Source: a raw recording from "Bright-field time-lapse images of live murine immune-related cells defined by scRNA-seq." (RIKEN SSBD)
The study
The depositors filmed single live mouse cells in bright field, then isolated each with an automated cell picker and profiled it by single-cell RNA sequencing, which gave its type. One set covers three cell lines (T cell, leukemia, hematopoietic progenitor); the other, which includes this file, covers primary peripheral blood mononuclear cells (CD4+ T, CD8+ T and B cells).

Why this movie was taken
It is one recording of many in a collection pairing live images with sequencing-defined cell types; it was not chosen for a particular event and may be uneventful. It follows one primary CD4+ T cell. Greyscale transmitted light, Nikon Ti2-E, 20x objective, one focal plane; there is no fluorescent marker, and brightness is optical contrast that depends on focus. 30 frames, 1 min apart, 0 to 29 min. The field is a 32 x 32 µm crop, enlarged 4x (bicubic) from 100 x 100 px, so 0.08 µm per pixel as shown and no real detail finer than 0.32 µm sampling. The crop appears re-centred on the cell (inferred), so travel cannot be read. Contrast is fixed; no frames dropped or averaged. No treatment, stimulus or control is recorded; medium, temperature and substrate are unknown.

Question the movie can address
What do the cell's outline, shape and internal texture do, if anything, over 29 minutes?

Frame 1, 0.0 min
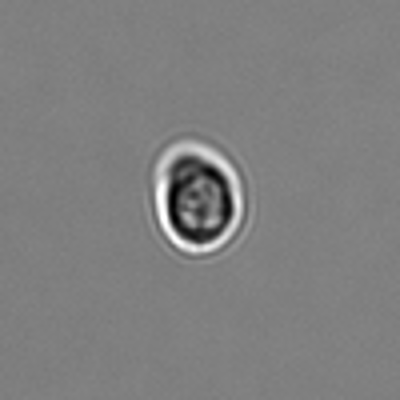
A primary mouse CD4+ T cell is resting here as a small, compact lymphocyte. Its body measures roughly 5–6 by 7–8 µm, allowing for the diffraction halo, which fits an unactivated cell better than an enlarged blast. In such cells the nucleus fills most of the volume, leaving a thin shell of cytoplasm with a few mitochondria and the centrosome. Beneath the membrane, an actin-myosin cortex holds the cell round. When local actin assembly or cortical weakening breaks that symmetry, T cells in other studies push out a lamellipodium or bleb, trail a uropod and crawl.

This cell is already slightly asymmetric: a rounded main body carries a shallow, paler cap at one end, set off from the body by a dark arc. The cap is probably cytoplasm lying outside the nucleus, either an early protrusion, a uropod or a bleb; one frame cannot say which, or whether it is moving. The mottled patches in the body probably reflect condensed chromatin and overlying organelles, though no marker confirms this. The smooth, unbroken outline gives no sign of lysis or of fragmentation into apoptotic bodies. With no recorded stimulus, the movie tests whether the cortex stays quiet or remodels spontaneously over 29 minutes.

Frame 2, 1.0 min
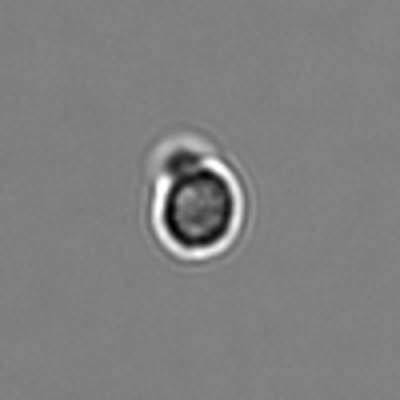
The T cell's cortex is active and the cell is on the move. Within a minute the shallow cap has become a distinct lobe about 2–3 µm across, while the whole cell shifts about 4.5 µm against the faint fixed background, almost directly away from the lobe. The lobe therefore trails. Notches now indent the outline on both sides where lobe and body meet, and the main body ahead of it is rounder. This pattern suggests that cortical actomyosin is tightening around the body and its neck while cytoplasm occupies the rear pole. The nucleus probably stays in the body, since it is too large for the lobe.

A trailing lobe fits a young uropod, the smooth contractile rear of a crawling T cell (PMC9090490), better than a leading lamellipodium. Blebs inflate in about 10–30 s (PMC4632591), so a bleb at the rear is not excluded, and one step cannot separate crawling from drift in the medium. The lobe's weaker halo suggests that it is thinner than the body or lies at another height. The body's mottling has softened, perhaps through organelle movement or rotation, but a focus change could do the same.

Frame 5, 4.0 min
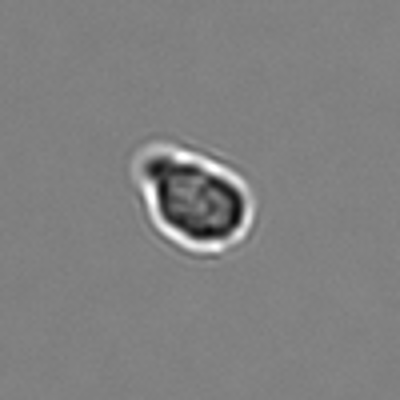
The T cell remodels its whole cortex while keeping one pole at its rear. Over these three minutes it travels about 13 µm, and the lobe stays within about 20° of directly behind. At 2 min the body becomes roughly triangular, with an inward-curved flank and a bulging corner; by 3 min it is angular, and by 4 min it has drawn out into an oval about 9 µm long, including the lobe, and 5 µm wide, with its long axis leading to the lobe. Shifting actomyosin tension with local protrusion would produce such minute-scale changes, and the nucleus, filling most of the body, probably deforms too.

The lobe survives throughout, shrinking to a small dark knob, and its notches nearly disappear as the body broadens into the neck. Single blebs retract over about 1–2 min (PMC4632591), so this persistence, together with the constant rear position, favours a uropod on a polarised, crawling cell. A drifting cell dragging a loosely stuck lobe could look similar. The changing internal pattern fits organelle movement or cell rotation, though focus may contribute.

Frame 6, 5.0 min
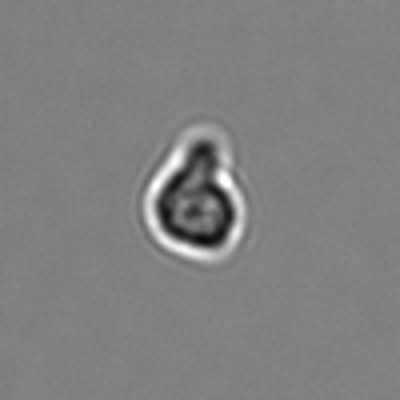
The T cell redraws its long axis as it advances another 4 µm, changing from an oval into a pear within a minute. The small knob gives way to a tapered stalk about 3 µm long and 2 µm wide that still trails, about 30° off directly behind, while the body ahead of it rounds up. The stalk's paler core runs straight into the body, so cytoplasm probably fills it, perhaps squeezed in by cortical actomyosin or drawn out by adhesion at the tip. The nucleus probably stays in the wider body.

The stalk's axis points roughly 60° away from the knob's, while the path bends about 20° in the same sense. A uropod swinging behind a turning cell could explain part of this; the rest may be rotation of a loosely held cell, or one rear protrusion replacing another between frames. One flank slopes smoothly into the stalk while the other is sharply notched, suggesting uneven cortical tension or bending at the neck. The new dark spot inside could be chromatin, an organelle or focus.

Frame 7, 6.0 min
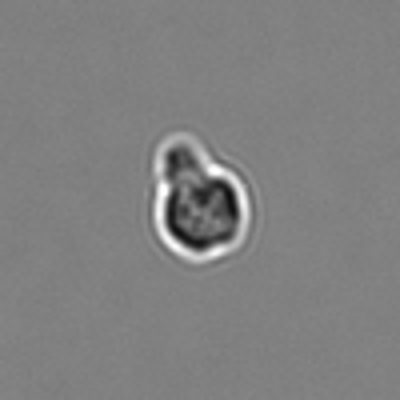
The T cell moves on about 6 µm in an unchanged direction, and its trailing protrusion swings roughly 30° into line directly behind it. The tapered stalk becomes a blunter, broader lobe, still about 3 µm long and now nearly 3 µm wide. Cytoplasm probably moved into the tip, through pressure from the contracting cortex. The deeper notch stays on the same flank while the lobe tilts away from it, so this is probably the same uropod-like protrusion pivoting rather than a replacement. A rear that realigns with the path is what a crawling cell would show, though a lobe dragged passively would also line up.

The formerly smooth flank gains a shallow notch, consistent with cortical tension now narrowing the neck from both sides. A dark wedge reaches from the neck into the body, and could be a cortical fold, an indented nucleus or an organelle. The leading side of the body also becomes angular and slightly concave, so remodelling is not confined to the lobe.

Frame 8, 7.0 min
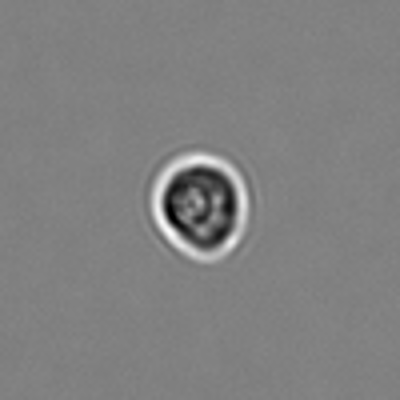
The T cell loses its trailing lobe from view and becomes compact within a minute, a smooth egg about 6 by 7 µm, while it advances another 5.5 µm and its path begins to bend by about 25°. Both neck notches and the concavity on the leading side also disappear, so the change involves the whole outline. The simplest reading is retraction of the rear: cortical actomyosin pulls the lobe in, and its cytoplasm returns to the body. The body need not swell noticeably, because a lobe that small would widen it by only a few percent. No fragment lies behind it, which argues against shedding.

Rotation could also hide the lobe by turning it along the viewing axis. The new dark arc around a paler centre, roughly 3 µm across, might be the lobe seen end-on, but a nuclear fold, organelles or focus fit too. The cell is still not a sphere: one flank stays flattened beside a blunt corner on the leading side, so a front may persist although the rear has lost its distinct lobe.

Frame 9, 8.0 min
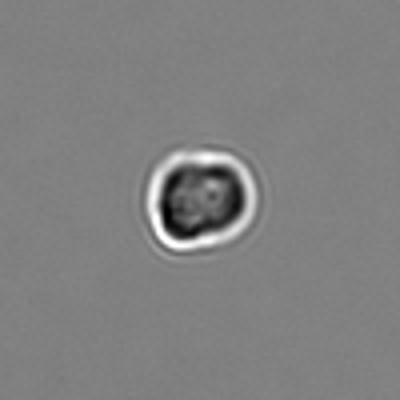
The T cell turns after losing its lobe. It moves another 4 µm, its path now about 65° from the direction it held at 6 min, and its long axis swings almost to the old short axis, ending within about 25° of the new path. The smooth egg becomes a broad, faintly two-part body, similar in size (about 7 by 5.5 µm). The flank that was flattened at 7 min now bulges, and shallow dents face each other across the body, leaving a waist roughly 5 µm wide. This fits cortical actomyosin tightening in a partial band while neighbouring regions relax, with the nucleus probably yielding slightly. The waist is too shallow, and the cell too small and unchanged in size, to suggest division.

The dark internal arc has gone, leaving smoother texture and a small dark spot, perhaps an organelle or nuclear detail, though focus may contribute. Rotation could turn the axis and rearrange the interior, but neither half matches the narrow earlier lobe. Because axis and path change together, repolarisation towards a new direction is likelier than tumbling on the spot.

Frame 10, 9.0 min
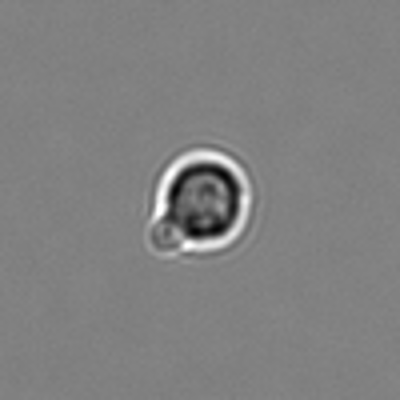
The T cell nearly halts, and a discrete lobe appears again. The cell shifts only about 1 µm in this minute, its slowest so far, while the waist goes, the long axis of the body shortens from about 7 to 6 µm, and a round lobe about 2–2.5 µm across sits where the corner of one half bulged at 8 min. That site is the rear quarter of the path just taken. The simplest reading is that cortical actomyosin tightened around the body and pushed cytoplasm out through a weaker patch of cortex. The lobe's roundness, narrow junction and pale interior fit a bleb containing mostly cytosol, although a small new uropod is still possible. The body's halo breaks at the junction, consistent with continuity, though an attached vesicle is not excluded.

Reappearance within two minutes suggests repeated extension and retraction, or a lobe turned back into view. The dark fleck in the lobe and the body's rearranged patches could be organelles or focus. The body's intact rim gives no sign of lysis.

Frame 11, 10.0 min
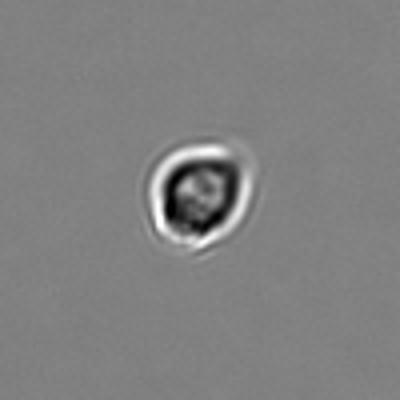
The T cell sets off again, moving about 4 µm with a newly formed corner in front and its lobe flattened on the rear side. At the corner, which points within about 15° of the path, the halo fades and a faint fringe about 1 µm wide lies beyond the dark rim. A thin actin-rich sheet at the leading edge could cause this, though tilt or focus could also weaken the halo. The round body has become a blunt lemon shape, drawn out towards the corner.

The discrete lobe of 9 min is now a low, paler cap almost flush with the body, with one small notch left at its edge. Because the cap lies close to where the lobe was, this is probably retraction in place: actin reassembles under the membrane and myosin draws the cytoplasm back in, as in blebs elsewhere. The lobe could also have tilted partly out of view. Corner in front and cap on the rear side make this the clearest front–rear arrangement so far. The changed internal patches may reflect movement of the nucleus or organelles.

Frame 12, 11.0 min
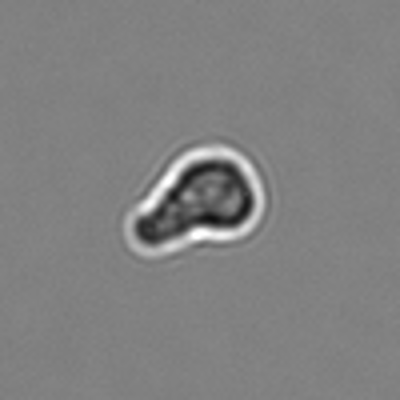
The T cell has polarised more strongly than at any point so far: within a minute the blunt lemon becomes a pear nearly 10 µm long, with a stalk about 4 µm long and 2.5–3 µm wide. The stalk points directly backwards along the path. It forms largely because the body advances about 2 µm while the rear end stays where it was, so the rear is probably held by adhesion or lags as the front pulls ahead. Cortical tension probably narrows the neck, and the nucleus probably stays in the 5 µm wide body.

The stalk leaves the same side as the 10 min cap, offset by about 30–35°. It is mottled and dark at its tip, which suggests organelles inside it, and its broad junction fits a simple bleb poorly. This "hand-mirror" form with a trailing handle resembles a lymphocyte with a uropod. The leading corner has rounded off and its fringe is gone, so the thin sheet I suspected there was transient or optical. The pear echoes 5 min, suggesting repeated polarisation.

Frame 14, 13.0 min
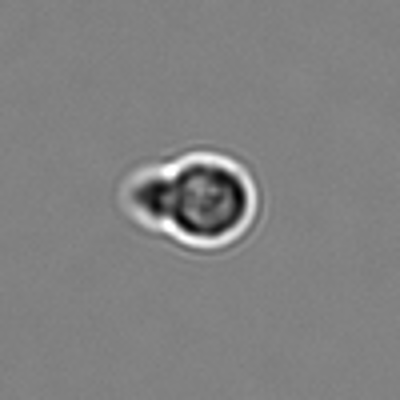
The T cell turns while keeping its tail behind it. It travels nearly 6 µm in two minutes, its path bends by nearly 50°, and the lobe swings 30–40° in the same sense, so the pivoting is probably a uropod following a turning cell rather than a lobe wandering round the cortex. The cell also sorts itself into two compartments, a nearly spherical body about 5.5–6 µm across and a short, pointed lobe about 3 µm long. The neck tightens in steps: at 12 min the previously smooth flank is sharply notched, the stalk turns blunt and the leading side of the body dents. By 13 min notches face each other across the neck and the dents are gone. This fits cortical actomyosin rounding the body and cinching its junction, with the nucleus probably held ahead of it. The dark rim crossing the junction may be the nuclear edge or a cortical fold.

The tapered tip fits poorly with a pressure-inflated bleb, which should be round, and favours a tethered or supported rear. Its faded, widened halo suggests that the tip is thinner or tilted out of focus.

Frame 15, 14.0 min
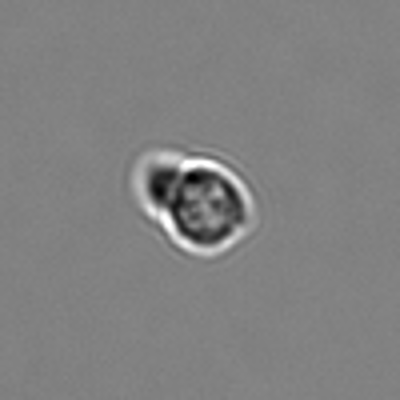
The T cell keeps turning, its path bending roughly another 30° as it moves 2.5 µm, and the lobe swings 25–30° in the same sense so that it still trails. The pointed lobe becomes a blunt cap about 2 µm long and nearly 3 µm wide, probably through cortical contraction at the rear, although tilt could also foreshorten it. The lost point weakens my 13 min argument for a tethered or supported tip, because that shape lasted no more than a minute or two.

A small corner has formed almost directly across from the cap, on the leading side and about 35° off the path, where the halo fades and the body's dark rim thins. The 10 min cell had the same pairing of a shortened rear lobe and a leading corner, so this may be one polarity axis, with a thin actin-based front opposing a uropod. Whole-cell tilt could produce both optical changes, but would not explain why they line up with the path. A pale curved seam separates cap from body, perhaps a membrane fold or overlap. The sharper internal patches may be chromatin, organelles or focus.

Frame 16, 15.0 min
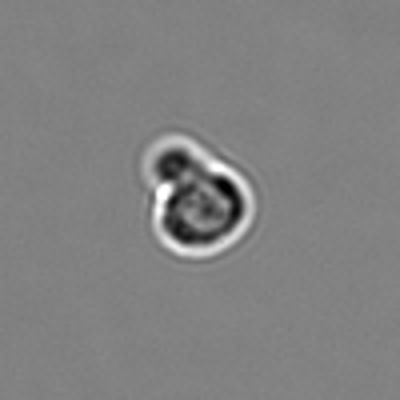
The T cell makes one of its longer steps, about 6 µm, with the lobe trailing almost directly behind. The rear end is carried along nearly as far as the body, so this is reshaping more than extension: the blunt cap rounds into a knob joined to the body by a short neck while the cell's overall length hardly changes. Cortical actomyosin probably tightened the neck behind the rounding body. The pale seam at 14 min has given way to a pale passage through a gap in the body's dark rim, which fits continuous cytoplasm and argues against an attached vesicle. The knob's crisper edge could also mean that a tilted lobe swung back into the focal plane.

The lobe has pivoted by about 20°, while the path bends only slightly. One flank now runs almost straight into it while the other is deeply notched, as at 5 min, suggesting bending or uneven cortical tension at the neck. The leading corner has rounded off, as it did from 10 to 11 min, so a visible thin front is brief even while the cell advances.

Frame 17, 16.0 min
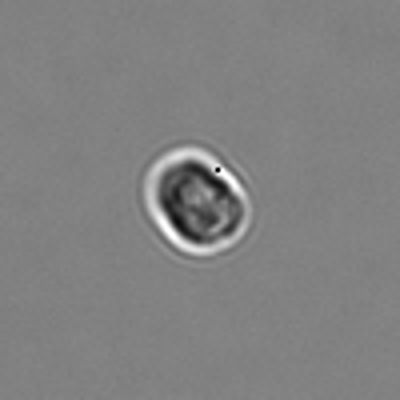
The T cell stops and shortens. It shifts only about 1 µm, and it does so by settling back: the front recedes about 1 µm while the rear end stays in place. The knob, neck and deep notch give way to a smooth oval about 7 µm long and 5.5 µm wide, its long axis still close to the former lobe-body line. This fits relaxation of the cortical constriction at the neck, letting cytoplasm and perhaps part of the nucleus spread into the lobe's position, more than the lobe being pulled into a round body. Tilting of the lobe could contribute.

At the former rear end, a paler crescent lies outside a dark inner arc, possibly cytoplasm capping the nucleus. The former leading end has a thinner rim and fainter halo between two slight shoulders, repeating the two-ended pattern of 10 and 14 min. Polarity may therefore outlast both the lobe and the movement. The isolated dark point in the halo is probably a saturated-pixel artefact rather than a granule. The intact rim still gives no sign of fragmentation.

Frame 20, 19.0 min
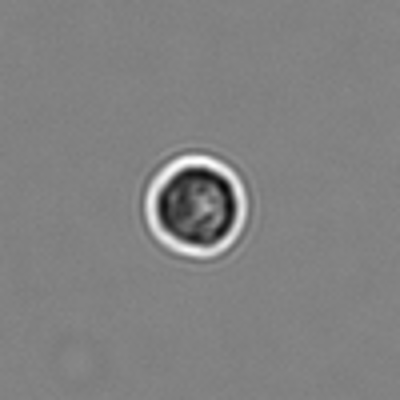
The T cell rounds up over these three minutes, going from an elongated oval to the most nearly circular outline so far, about 6 µm across, yet it still covers about 11 µm. Movement comes in unequal steps, about 5 µm, then less than 1 µm, then 5 µm again. At 17 min the body first turns angular, and the halo dissolves into a faint fringe at one corner, about 55° to one side of the path, perhaps a brief thin protrusion or local tilt. By 18 min the corner and fringe are gone and the outline is a broad oval, which rounds further by 19 min.

The simplest reading of the shape is that cortical tension has evened out, with actomyosin pulling similarly all round. The size is compatible with the same volume in a rounder shape, so cell shrinkage need not be invoked. An elongated cell standing on end could look circular too, although the circle is slightly wider than the 16 min short axis.

A 5 µm step by a nearly round cell without a visible tail is weaker evidence for crawling and makes some passive drift plausible. The internal patches rearrange throughout, consistent with rotation or organelle movement.

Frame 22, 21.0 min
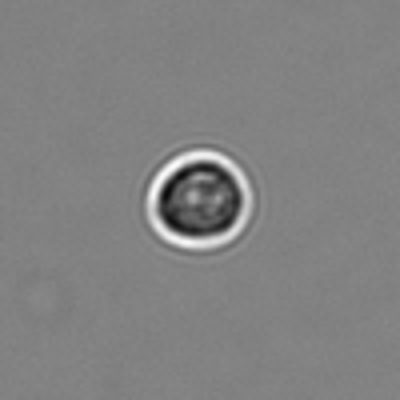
The T cell stays nearly round but keeps moving, covering nearly 6 µm in two minutes. A faint out-of-focus object and the rest of the background shift together relative to the cell, so it is the cell that changes place. It also makes a small local change at 20 min and reverses it within a minute. Along one shoulder, about 2 µm of the body's dark rim thins and the halo gives way to a faint fringe, much as at 10 and 17 min. This shoulder faces backwards along the path, so it is not the front; a small rear bleb or remnant of the uropod is plausible, but local tilt could look the same. By 21 min the rim is whole again and the cell is a blunt, rounded triangle about 6.5 by 6 µm, suggesting that cortical tension is still slightly uneven.

A round cell that travels without visible front or tail is either crawling on protrusions below or outside the focal plane or being carried by the medium; the movie cannot separate these here. The internal patches rearrange again, so rotation remains possible.

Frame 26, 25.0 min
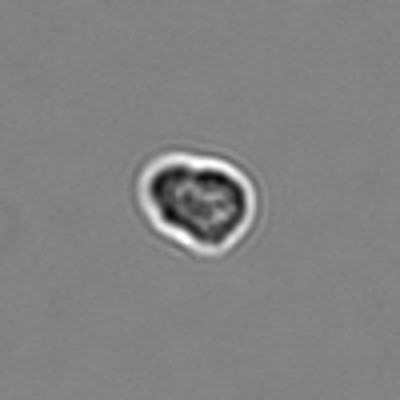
The T cell ends its rounded spell and polarises again abruptly, after almost stopping. It moves 4 µm to 22 min, where one shoulder forms a blunt corner with a thinned rim. It then shifts only about 1 µm a minute until 24 min. The corner is withdrawn by 23 min to a near-circle about 6 µm across, leaving only a tiny nick. Then, still nearly stationary, the cell stretches within a minute into an oval about 7.5 µm long and 5 µm wide, with a notch close to the nick. By 25 min facing indentations narrow it to a waist of roughly 4–4.5 µm, with a sharp corner on the broader half, and the cell shifts about 3 µm roughly across its new axis, so neither end clearly leads yet.

This suggests that even cortical tension gave way to a partial actomyosin band, perhaps starting where the cortex was already uneven, with the nucleus probably squeezed too. Shape change comes before renewed travel, which fits active repolarisation. The axis swings about 40° in the last minute, so rotation may contribute, though it would not readily explain the deepening waist. Division remains unlikely without growth.

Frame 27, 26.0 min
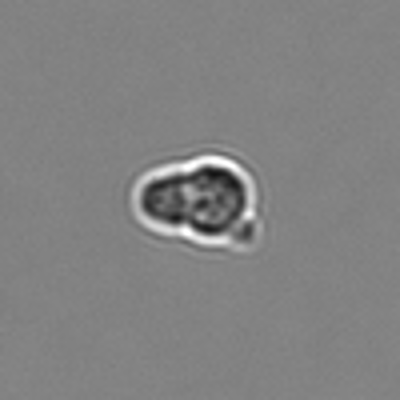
The T cell sets off again with a clear tail: it moves about 5.5 µm, broader half first, and the narrower half trails directly behind. Its waist cinches to about 3.5 µm, and main body and narrower lobe together span just over 8 µm. Tightening of the partial actomyosin band probably squeezes cytoplasm, and perhaps part of the nucleus, into this rear compartment, which fits a broad uropod.

A small knob about 2 µm across also appears, on the leading side of the broader half and about 35° off the path. The long axis turns by about 20°, and the knob lies roughly 30° round from the 25 min corner in the same sense, so whole-cell rotation probably carried that corner round while it grew into the knob. Its leading position argues against a uropod; a pressure-driven bleb or small frontal protrusion fits better. The weak halo suggests the knob is thin or off the focal plane. The body's rim thins at the junction, favouring continuous cytoplasm, but an attached vesicle or particle is not excluded.

One knob on an otherwise intact outline is poor evidence for apoptotic fragmentation.

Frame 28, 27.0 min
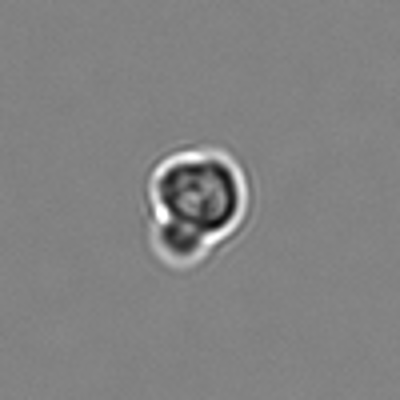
The T cell pulls in its tail. Within a minute the rear end moves forward about 6 µm while the front advances only about 3 µm, so the narrower half merges into the outline, the waist disappears, and the main body becomes a compact, slightly angular round about 6 by 5.3 µm. This is what rear retraction by actomyosin would look like in a crawling cell, with squeezed cytoplasm, perhaps with part of the nucleus, driven forward. Tipping of the long cell toward the viewing axis would also shorten it.

A single rounded lobe about 3 µm wide remains on one flank, at nearly a right angle to the path and roughly midway between the former knob and the former narrow half, so position alone cannot identify its source. Its weak halo matches the knob better, suggesting that the knob swung about 65° backwards and filled as the body contracted. If so, its growth argues against the inert particle I allowed at 26 min, and its blunt shape fits a bleb. A dark rim crosses the junction, as at 13 min, so it could be a nuclear edge or cortical fold, and continuity is not directly shown. A shallow nick on the far side suggests that cortical tension is still uneven.

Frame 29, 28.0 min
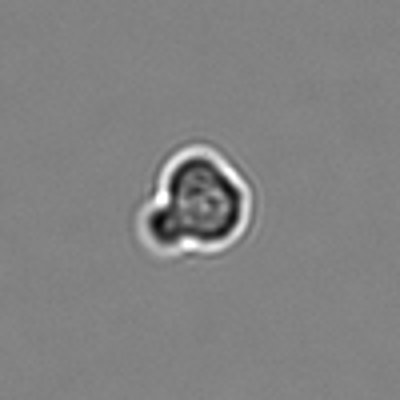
The T cell moves straight on by about 4.5 µm and seems to turn as a unit. The lobe swings about 35° around the body, from the flank towards the rear, and the far-side nick of 27 min, now a broader flattened flank, moves by a similar angle in the same sense. Matching shifts at opposite sides favour whole-cell rotation over a lobe sliding back along the cortex or being replaced. The lobe, which first appeared as a knob on the leading side, now lies behind the body's midline, so it may be becoming the tail or simply being swept back.

Rotation is not the whole change, because the body also becomes a rounded triangle about 6 by 7 µm and the lobe narrows to about 2.5 µm, with sharp notches on both sides of its neck. Uneven cortical actomyosin tension, including renewed tightening at the neck, could do this. The dark rim that crossed the junction at 27 min is now largely open, which favours continuous cytoplasm and suggests that the rim reflected overlap or tilt more than a lasting barrier. The lobe's darker contrast may mean it moved nearer the focal plane. A bleb or short uropod both remain possible.

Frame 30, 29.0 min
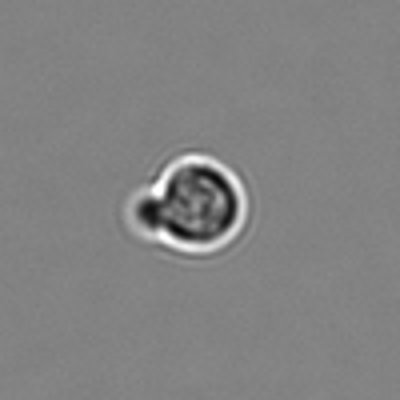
The T cell rounds up its body but keeps its lobe, ending the recording polarised and still moving, about 3 µm in the last minute. The rounded triangle becomes a near-circle about 6 µm across and the flattened far flank fills out, so cortical actomyosin tension has probably evened out everywhere except at the neck. The lobe shrinks to a knob about 2 µm across and swings nearly 30° further, to the rear side of the cell, about 45° off directly behind, as the path itself bends about 30°. With the flattened flank gone, no opposite landmark can test whether the whole cell turned again.

The body's dark rim opens at the junction and the mottled interior reaches the knob's base, which supports continuous cytoplasm. The knob's loss of its pale core and its broader, weaker halo fit a thinner or tilted lobe. Having lasted at least two minutes and ended at the rear, it fits a short uropod slightly better than a single bleb, but neither is excluded.

Over 29 minutes this small lymphocyte repeatedly polarised and rounded without visible growth, division or fragmentation. It travelled about 87 µm from its start, usually with its lobe behind, so front and rear can be read in most lobed frames; crawling is likely, but drift is not excluded.

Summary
This small CD4+ T cell travels while switching between a polarised, lobed form and a compact, rounded one. Against the faint fixed background it covers about 104 µm of path and ends about 87 µm from its start, at a mean of 3.6 µm/min and 0.9–7.1 µm in single minutes. The lobe usually trails: in 15 of 19 lobed or elongated frames it lies within 45° of directly behind. That arrangement matches a crawling T cell, with an actin-driven front and an actomyosin-rich uropod (PMC9090490). The nucleus probably stays mainly in the body.

A shallow cap became a trailing lobe by 1 min, persisted through an oval at 4 min and a stalk at 5–6 min, and was gone from view at 7 min as the path turned. After a near-halt at 8–9 min the cell moved off in a new direction. By 11 min its body had pulled ahead of a stationary rear into a hand-mirror shape nearly 10 µm long. The lobe swung round behind as the path curved back, until the cell stopped and merged it into an oval at 16 min. The cell was nearly round from 19 to 23 min. It stretched while almost stationary at 24 min, trailed a narrow half behind a waist of about 3.5 µm at 26 min, pulled that tail in by 27 min, and ended with a 2 µm knob at 29 min. Growth, division and fragmentation were not seen.

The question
The answer on outline and shape is clear: the cell remodels reversibly on a scale of a minute or less, from nearly round (7, 19, 21 min) to lobed or elongated (5, 11, 13, 26, 29 min). Even the rounded spell ended in renewed polarisation at 24–26 min.

The answer on internal texture is weak. The mottling rearranges in most frames, but nuclear or organelle movement, rotation and focus cannot be separated in one unlabelled plane. Tilt could also hide or foreshorten a lobe, so some apparent retractions (7, 10, 14 min) are uncertain.

Travel can be read, but its cause is less certain. The alignment of lobe and path through turns, the stops and the stationary rear at 11 min favour crawling. Passive drift may add to it, because this cell also moved while round, and a round cell in another recording of the collection moved about 7 µm/min.

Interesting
1. The lobe is probably a uropod. Confidence is high that it usually trails, moderate for uropod identity. Phosphorylated ERM proteins, CD44 and centrosome position would test identity; tracking beside inert beads would measure drift.

2. Turns and stops coincide with remodelling: the lobe vanishes during the 6–8 min turn, and movement nearly stops at 8–9, 15–16 and 22–24 min. T cells elsewhere show run-and-stop migration, with longer, thinner shapes in runs (PMC9090490). Here round and lobed spells overlap in speed, so confidence is moderate. Faster imaging of many cells with F-actin and myosin labels would test it.

3. At 10 and 14 min a thinned-rim corner faces forward, opposite a shortened lobe. It could be a brief actin-rich front, but tilt is possible and confidence is low. The knob of 26–29 min began on the leading side and ended at the rear, by rotation or rearward flow of the cortex; cortical markers would separate these.

